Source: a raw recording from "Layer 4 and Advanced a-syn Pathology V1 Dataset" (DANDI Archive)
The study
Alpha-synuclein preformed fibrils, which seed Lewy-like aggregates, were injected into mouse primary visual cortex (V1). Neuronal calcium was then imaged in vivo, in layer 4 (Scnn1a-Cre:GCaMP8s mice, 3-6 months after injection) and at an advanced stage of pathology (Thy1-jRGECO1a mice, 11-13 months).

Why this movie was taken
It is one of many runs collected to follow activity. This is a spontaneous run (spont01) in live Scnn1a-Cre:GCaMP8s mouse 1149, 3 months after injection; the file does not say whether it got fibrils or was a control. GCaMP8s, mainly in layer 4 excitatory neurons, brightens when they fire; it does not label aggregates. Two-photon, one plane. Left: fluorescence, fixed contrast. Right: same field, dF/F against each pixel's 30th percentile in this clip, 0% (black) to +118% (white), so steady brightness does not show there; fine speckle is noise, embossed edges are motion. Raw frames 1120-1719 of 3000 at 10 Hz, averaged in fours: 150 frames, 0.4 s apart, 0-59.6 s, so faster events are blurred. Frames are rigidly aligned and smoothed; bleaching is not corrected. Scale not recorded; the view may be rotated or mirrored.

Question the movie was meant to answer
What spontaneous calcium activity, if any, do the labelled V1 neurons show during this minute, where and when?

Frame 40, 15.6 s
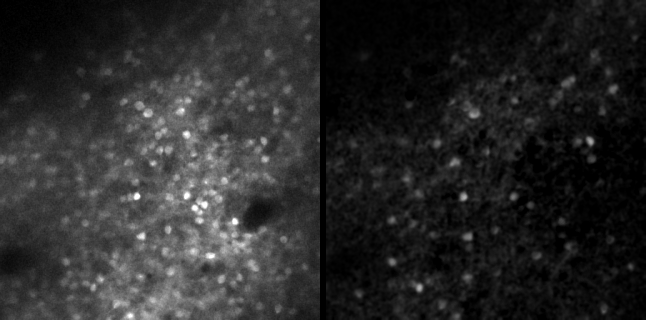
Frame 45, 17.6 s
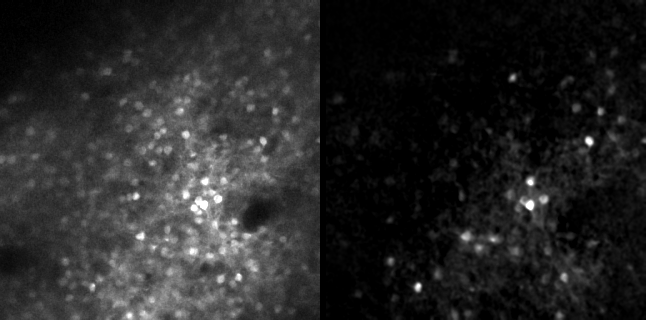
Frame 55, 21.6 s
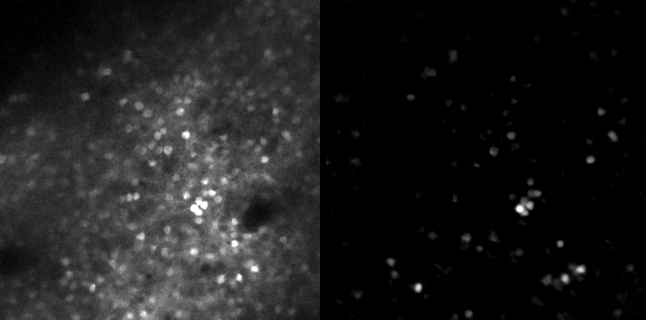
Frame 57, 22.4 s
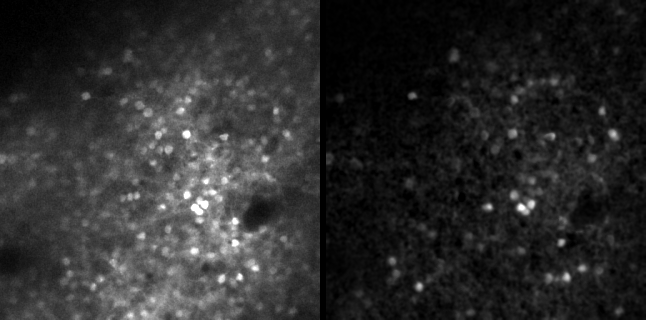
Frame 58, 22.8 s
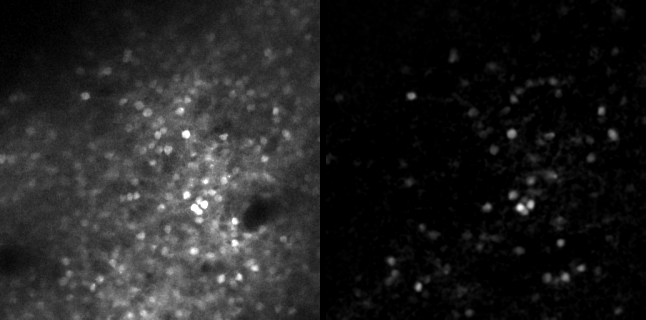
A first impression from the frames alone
Some neurons fall below their own baseline while neighbours and neuropil are active. Seen: at 18.4 and 20.4 s a soma-sized black disc stands out beside the vessel while neuropil and nearby somata are raised. It lies where a neuron bordering the vessel was bright at 13.6 s and again at 28.0 s, so it is probably a labelled cell and not an unlabelled gap. A similar dark disc at 38.8 s lies about where a cell with a process was bright at 27.2 s and again at 45.6 s. The notes describe only which cells rise. Inference: some neurons may be actively suppressed during shared activation, for example by local inhibition. A plainer possibility is that a cell active for much of the clip has a high 30th percentile, so its ordinary resting level displays as black. In-plane motion at 18-19 s could also contribute.

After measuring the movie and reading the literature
Black spots are usually-bright neurons going quiet
The two black spots in the activity panel are real nerve cells whose brightness dropped for a few seconds, but the display's zero was set from a busy minute, and neither these cells nor the cells counted in six movies showed suppression linked to activity around them.

The black discs are there, in 2 of 2 named places, and both are labelled neurons. A soma beside the vessel (cell A) is black at about 18.4-20.8 s while neuropil round it is high. A second soma is black at 38.8 s, but neuropil round it was not consistently raised, so only one of the two fits 'dark while its surroundings are active'.

First, what goes against a simple display explanation. After local neuropil is subtracted, A is 5-18% lower in the disc than in its three other troughs. The second cell is at its lowest of the minute, so a return to its usual quiet level is not shown. A true resting level cannot be had from this clip, and axial motion was not measured.

What is seen is a fall from a high level. The panel's zero is each pixel's 30th percentile in one minute. A is bright for most of that minute: dark-subtracted fluorescence 1132-1190 in bright stretches, 30th percentile 934, disc 835, later troughs 725-772. The later troughs overlap field-wide dimming; divided by field brightness all four are similar. Against a 5th percentile A's disc is -4% to +1%. In-plane motion of at most 0.5 px does not explain it.

Is there suppression linked to activity nearby? In six movies of 153-175 detected cells, 0-2.5% of cells were more negatively correlated with neuropil than every time shift, against about 4% by chance, with or without leak subtraction. Artificial drops of 20% were found in 27-65% of cells, so common suppression would show; isolated suppressed cells might not. In 6 of 6 movies dark somata met raised neuropil less often than in all 25 time shifts, also after leak subtraction. Cells whose dark events were very deep were no commoner than in shifted controls (17 of 40 in this movie, 0.42, shifted 0.56-0.73). A's own correlation with neuropil is positive; the second cell's is near zero.

So the count supports no suppression, and the black colour comes from the baseline and from clipping. That the high level is firing and the low level rest is inference. The nearest paper opened, PMC7815594, already describes pauses of tonic cells appearing as negative deviations; nothing beyond two example cells is left as new. No dataset paper was found, and whether this mouse received fibrils is unknown, so nothing bears on pathology.

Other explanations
1) Active suppression of these cells by local inhibition (about 10%). For: A's disc falls when neuropil is high (rank 0.82) and is its lowest trough after ring subtraction. Against: over the clip A's leak-subtracted r with far neuropil is +0.23 (93rd percentile of shifts), the second cell's -0.06 (38th percentile); A versus the three-cell bright group r=-0.17, 9th percentile, not significant. Population: cells below all 25 shifts were 0-1.7% without and 0.6-2.5% with leak subtraction in six movies of 153-175 cells; chance about 4%. Injected drops of 10/20/30/40% raised it to 11/28/56/71% in the main movie, so common suppression would show but isolated cells or small drops could be missed. Needed and not possible here: a true resting level, spike rates, behaviour, the other 2,400 raw frames of the run.
2) In-plane motion (about 4%). For: shift signs flip around frames 45-53 and 97-100, and frame 98 is embossed. Against: drops last several frames through both signs and survive the local-maximum readout.
3) Axial motion or field dimming (about 4%). For: field and vessel dim in several episodes; axial motion was not measured. Against: neuropil round A was not dim during its disc.
4) Unlabelled gap: excluded for both, bright labelled somata.

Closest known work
Nearest, PMC7815594 'Calcium Imaging and the Curse of Negativity' (opened, passages read). Same: tonic firing raises the fluorescence baseline, so a pause appears as a negative deviation that non-negative analysis discards. Differs: real zebrafish data and simulations; here no inhibition is established. Left as new: nothing beyond two example cells.
PMC5030095 (opened, passages): mouse V1 layers 2/3 and 4; fifth percentile as F0. Differs: locomotion study.
PMC8643497 (opened, passages): alpha-synuclein cortex in vivo, GCaMP6s, neuropil correction, sliding 8th percentile. Differs: striatal seeding; passages read do not describe this.
PMC5955878 (opened, passages): V1 neurons and neuropil reduced in absence seizures. Differs: seizure model with neuropil falling.

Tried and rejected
Raw brightness alone as a floor test was rejected because the whole field dims at times. The soma/ring ratio from the same mouse's other runs was not used as a resting floor: cell A sits at the frame edge and the ratio differs between runs. The first shortage of dark-soma/raised-neuropil frames (269 versus 541-774) could come from neuropil leaking into the soma, so it was repeated with leak subtraction; the shortage shrank but stayed. The larger P30-to-P5 gap in event cells (0.131 versus 0.073) follows partly by construction. Saturated pixels are 0.1%, but A's bright plateau nears the display ceiling, so its drop may be understated. Excerpting and projection: the 30th percentile of a 60 s excerpt creates the zero and clipping creates the black disc; four-frame averaging cannot create a drop of several seconds, which is also in the left panel.

